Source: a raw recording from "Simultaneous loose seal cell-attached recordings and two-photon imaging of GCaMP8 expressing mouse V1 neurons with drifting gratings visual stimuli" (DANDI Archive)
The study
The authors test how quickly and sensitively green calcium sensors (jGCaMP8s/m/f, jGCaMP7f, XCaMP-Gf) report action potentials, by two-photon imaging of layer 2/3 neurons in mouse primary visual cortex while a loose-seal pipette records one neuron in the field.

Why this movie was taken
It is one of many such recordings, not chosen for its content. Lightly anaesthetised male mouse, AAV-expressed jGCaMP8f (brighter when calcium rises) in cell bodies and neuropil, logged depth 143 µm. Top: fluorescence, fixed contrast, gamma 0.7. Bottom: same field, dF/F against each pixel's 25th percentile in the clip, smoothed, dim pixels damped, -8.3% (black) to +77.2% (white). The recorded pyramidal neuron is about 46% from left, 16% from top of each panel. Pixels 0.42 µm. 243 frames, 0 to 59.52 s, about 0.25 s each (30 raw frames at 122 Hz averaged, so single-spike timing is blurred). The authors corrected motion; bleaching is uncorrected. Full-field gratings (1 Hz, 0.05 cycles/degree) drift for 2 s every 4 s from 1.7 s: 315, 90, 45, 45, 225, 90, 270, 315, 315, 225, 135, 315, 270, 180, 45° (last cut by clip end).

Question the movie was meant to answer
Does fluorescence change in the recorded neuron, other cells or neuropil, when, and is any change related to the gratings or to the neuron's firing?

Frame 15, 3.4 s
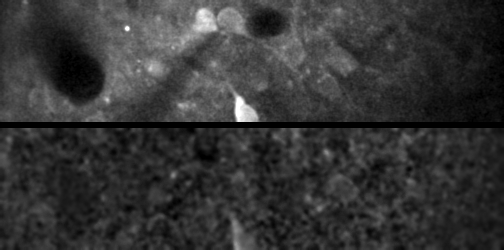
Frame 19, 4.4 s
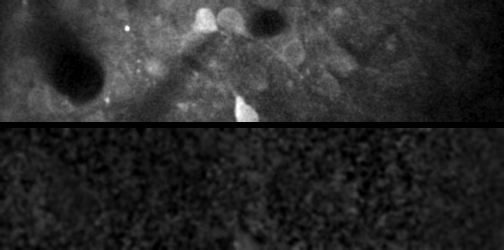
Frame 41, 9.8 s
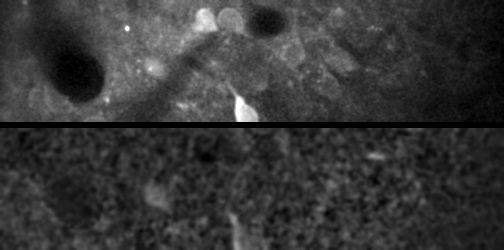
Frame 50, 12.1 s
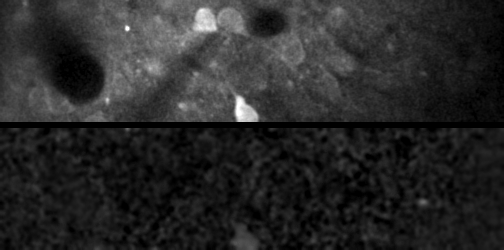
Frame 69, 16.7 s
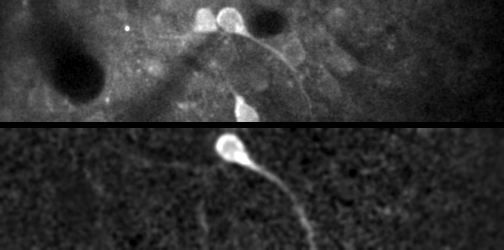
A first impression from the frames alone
The constantly bright partner cell may be modulated with opposite sign: dim during gratings, faint cytoplasmic ring after them. The notes call this soma steady. In dF/F, a faint ring matching its outline stands out at 20.2, 40.6 and 44.8 s, about 0.5 to 1.1 s after the 225°, 225° and 135° gratings end. The same soma looks darker than its surroundings at 3.4 and 9.8 s, and again during the neuropil surge at 32.0 s. A ring that spares the nucleus fits cytoplasmic calcium. High resting brightness plus weak inverse modulation would fit a tonically firing cell, perhaps an interneuron or stimulus-suppressed cell, with post-stimulus rebound. Alternatives are a slow baseline trend, since it is also dark at 1.5 s before any grating, and small focus shifts that outline a bright cell. Cell type is a guess.

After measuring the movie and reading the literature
Bright cell shows no clear response to stripes
A very bright nerve cell that seemed to dim when the mouse saw moving stripes and glow afterwards showed no dependable change of its own; the tissue around it brightened and faded with the stripes while the cell drifted slowly, for a reason we could not settle.

The rings and dark patches that the reader described are visible in the named frames, 3 of 3 each, except that at 32.0 s the cell is bright, +11.3%. The question is whether they mark a cell that gratings suppress and that rebounds afterwards.

Evidence against my reading comes first. Ring peaks above one robust SD occur after 7 or 8 of 14 gratings, depending on window, compared with 4 of 14 during and 5 of 14 before. Sideways movement, which I first favoured, cannot make the rings: moving a static cell by the measured shifts predicts at most 0.4%, against 2.2 to 3.4% seen. Axial movement could not be measured. With the source paper's neuropil factor of 0.8, the mean signs match the reader's idea, -0.67±0.76% during and +0.64±0.84% after.

Still, no dependable grating-locked response appears. The cell changes by +0.58±0.63% during gratings, falling in 7 of 14. The ring changes by +0.28±0.34% afterwards, rising in 9 of 14. Removing clipped pixels or changing detrending makes little difference, and the sign after neuropil correction depends on the factor assumed. The same analysis sees the neuropil and a responsive soma below. A 3% dip would have been found, a 2% dip marginally and 1% missed. So small suppression is not excluded; large suppression is.

Seen in the data is a field that brightens about 3% with gratings and fades after, beside a soma that does not clearly follow. Vessel lumens show the same relative darkening and recovery. In four of five other movies the field also brightens, and 18 of 19 bright objects there look darker than their surround during gratings, although all 19 brighten themselves; where the field does not brighten it is 4 of 8. The post-grating ring did not repeat: it went the other way in 13 of 13 objects of two movies. The soma also drifts from -0.9% to about 5.5% over the minute, which against a fixed baseline makes early frames dark, one before any grating, and later ones bright.

Untested is why the cell drifts and why single rings appear. Slow calcium or axial movement would both fit, and cell type and health are guesses.

The source passages do not mention this cell. Grating-driven neuropil stronger than nearby somata, negative signals from neuropil subtraction and grating-suppressed VIP cells are all published. Nothing new is established. I put 82% on contrast plus drift, and 6 to 7% on weak real suppression with rebound.

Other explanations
(1) Weakly grating-suppressed, tonically active cell with rebound: about 0.07. For: right signs at neuropil factor 0.8 or 1.0; ring peaks in 7-8 of 14 after against 4 of 14 during; lower-right quadrant. Against: whole-cell dip in only 7 of 14 raw; sign depends on the assumed factor, reversing between 0.4 and 0.6 in two of three detrendings; mean ring effect within 1 SE; no cell-type label. (2) Slow calcium change in this cell not locked to gratings, or axial movement, as the cause of drift and rings: undecided, compatible with the main reading. (3) Tuned response: soma and ring after-minus-during vary by direction, for example ring -2.04 and -1.31 after both 270° gratings and -1.66 and -0.61 after both 90°, against +1.35 for the single 135°; the named 225° gave +0.78 and +0.03. With 1-4 repeats this cannot be told from chance. (4) Bleed from the patched neighbour: plausible at 16.7-17.5 s, not at 40.6 or 44.8 s, when it did not fire. (5) In-plane motion as source of rings: rejected (predicted at most 0.4% against 2.2-3.4%), although ring-core correlates with soma y shift 0.35 and vessel y shift 0.44.

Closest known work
Nearest for the explanation: PMC5519560 (opened): L2/3 V1 neuropil responds to gratings more reliably than nearby somata, more so under light anaesthesia; same layer and stimulus type, different sensors (OGB, GCaMP6s). PMC5823956 (opened): neuropil subtraction can give negative signals when neuropil exceeds the soma; same pitfall, other data. Nearest for the reader's idea: PMC7591255 (opened): VIP cells suppressed below baseline by high-contrast gratings, in identified cells; no label and no dependable dip here. PMC11232372 (opened): GCaMP-filled neurons do not join evoked activity; neonatal slices, an analogy only. PMC6098074 (opened): CR interneurons; no rebound in the passages. Search results only, not opened: PMC9699699 (GCaMP toxicity), PMC12369306 (rebound after optogenetic inhibition). What is left as new: nothing established.

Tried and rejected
Tests the claim needs: (1) offset-aligned average, run, flat within SE; (2) rim control on speck and vessels: relative darkness run on both (speck -1.54±0.94% during, +0.94±1.05% after), while rim traces of them were not made; (3) axial displacement, not possible without a z-stack; speck width is a weak proxy (r 0.27 with ring); (4) 122 Hz traces, not available. Clipping and detrending width do not change the result. Whole-cell post-grating estimates do not support rebound in the raw trace (5 of 14 positive). Surround-referenced ring index does vary with grating phase (0.06 at 0.5 s, 1.29 at 3.0 s), but half its reference is neuropil, so ring-minus-core was used. Regressing out neuropil, motion and time leaves -0.34±0.37% during. First registration script failed. Segmentation in a check merged this soma with its neighbour, so that row is not used; of the other 6 main-movie objects 4 fall relative to surround during gratings. Could processing have produced it? Yes, in part: the per-pixel 25th-percentile baseline turns drift into dark-then-bright frames, and viewing dF/F beside neuropil supplies the contrast. Smoothing of 1.7 px and 8-bit gamma coding soften rim/core measures; 0.25 s averaging cannot hide second-long changes; the clip is 7,290 of 19,520 raw frames.

